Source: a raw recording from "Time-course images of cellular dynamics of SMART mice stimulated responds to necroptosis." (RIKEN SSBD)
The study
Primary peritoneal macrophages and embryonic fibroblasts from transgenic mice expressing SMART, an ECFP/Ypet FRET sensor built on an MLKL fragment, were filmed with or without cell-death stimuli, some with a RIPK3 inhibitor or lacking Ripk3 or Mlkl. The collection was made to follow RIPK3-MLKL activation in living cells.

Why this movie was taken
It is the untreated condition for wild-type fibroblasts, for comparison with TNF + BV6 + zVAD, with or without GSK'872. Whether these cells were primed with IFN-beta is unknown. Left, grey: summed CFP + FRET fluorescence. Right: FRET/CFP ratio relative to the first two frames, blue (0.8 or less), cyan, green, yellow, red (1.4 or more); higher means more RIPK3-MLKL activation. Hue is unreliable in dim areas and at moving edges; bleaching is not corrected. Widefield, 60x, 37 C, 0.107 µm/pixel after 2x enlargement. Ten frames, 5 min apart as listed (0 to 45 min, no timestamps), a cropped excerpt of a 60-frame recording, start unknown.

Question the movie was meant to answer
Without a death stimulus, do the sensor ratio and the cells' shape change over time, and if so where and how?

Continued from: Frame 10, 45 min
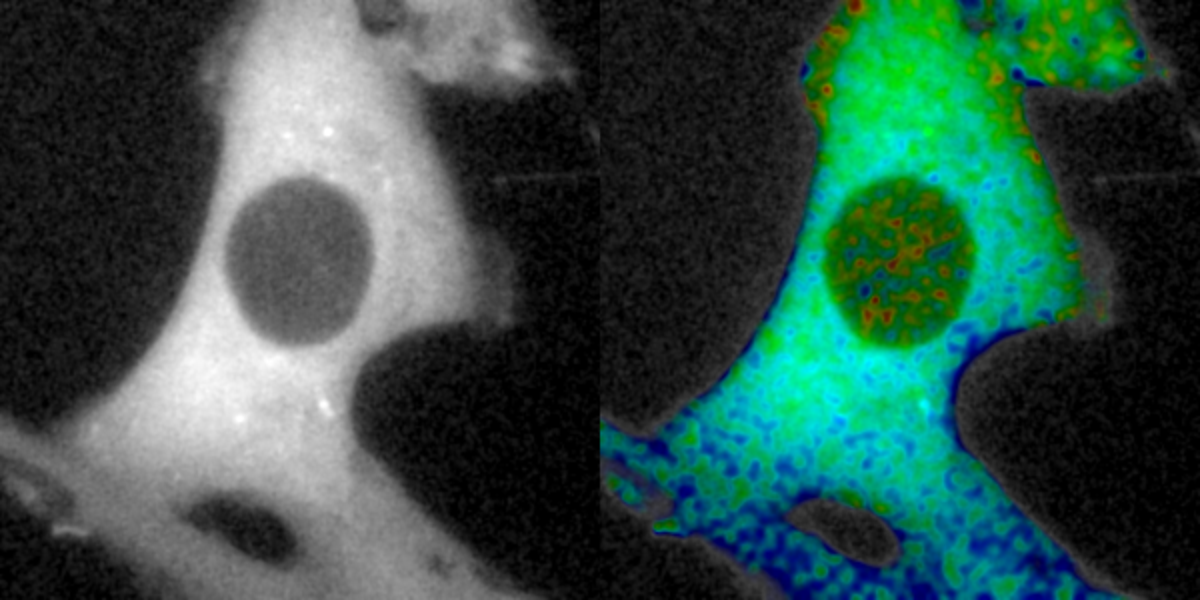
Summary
SMART's FRET rises as RIPK3-activated MLKL oligomerises and moves to membranes [PMC6203740], while its distribution also outlines the cell. In this unstimulated fibroblast, the edge changed far more than the sensor. An anchored corner and its fibre were lost by 5 min, and the concave margin then smoothed, probably as actomyosin tension redistributed among the remaining adhesions. A neighbour's lamella arrived by 10 min and met or underlay the cell's base by 15 min, leaving a gap that fluctuated through 45 min. The ruffled flank drew back its corner by 15 min, then carried a lobe that was broad at 20, 30 and 40 min, reduced at 25 and 35 min, and a smooth sheet at 45 min. This suggests irregular competition between actin-driven protrusion and retraction. At the far end, thick cytoplasm steadily filled what had been thin lamella, beside a ruffling sheet of uncertain ownership that repeatedly joined and parted from the body. The nucleus moved toward that end, yet stayed smooth and sensor-poor. The cytoplasm kept its sensor, so the membrane probably remained intact.

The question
For this cell the movie answers it. Shape clearly changes: the corner retracts by 5 min, the base is bridged by 15 min, and the flank and far end remodel through 45 min. The cell body's median ratio stays within about 1% of baseline (0.99 to 1.00). The far-end side is slightly high throughout (about 1.02, against 0.97 near the base), so the elevation there is a standing gradient that becomes more visible as the body fills that region. Nuclear and edge speckles are unreliable. In the companion recording with TNF, BV6 and zVAD, the body's ratio climbs to about 1.18 by 30 min as the cell contracts and rounds. With GSK'872 added, a cell rounds up and reappears as two, probably dividing, without a ratio rise. Reshaping alone therefore need not move the sensor, and the untreated cell shows no evident MLKL activation or necroptotic rupture. One cell, an unknown start and uncorrected bleaching prevent a general conclusion; the other untreated clip appears to show the same cell earlier, so it is not an independent replicate.

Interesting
1. The nucleus moves about 5.5 µm toward the far end between 0 and 45 min, and its outline enlarges by about a fifth in area with equally sharp edges, so defocus is an unlikely cause. The signal around it falls by about 13% while the body keeps its sensor, which fits cell and nucleus flattening together. In mesenchymal stem cells and 3T3 fibroblasts, nuclear projected area follows cell spreading [PMC4177564]. Nuclear swelling remains possible. Confocal stacks with a DNA label would separate these, and myosin or LINC-complex inhibition would test force transmission.

2. The cell has a persistent ratio gradient, and the basal neighbour reads low from 0 min. The gradient has nearly the same direction and slope in the late frames of the other untreated clip, so uneven illumination or background is a leading explanation. Thickness or real differences in basal signalling remain possible, and the neighbour is dim enough for its ratio to be unreliable. I am confident of the pattern but not its cause. A uniform dye field, Ripk3-deficient cells, GSK'872 and a non-responsive sensor would test it.

3. Bright perinuclear puncta become more evident from 10 min and persist to 45 min without a ratio rise. They may be vesicles, sensor aggregates or autofluorescent lysosomes; confidence is low. Lysosomal and endosomal markers, sensor-free cells and faster z-stacks would distinguish them.

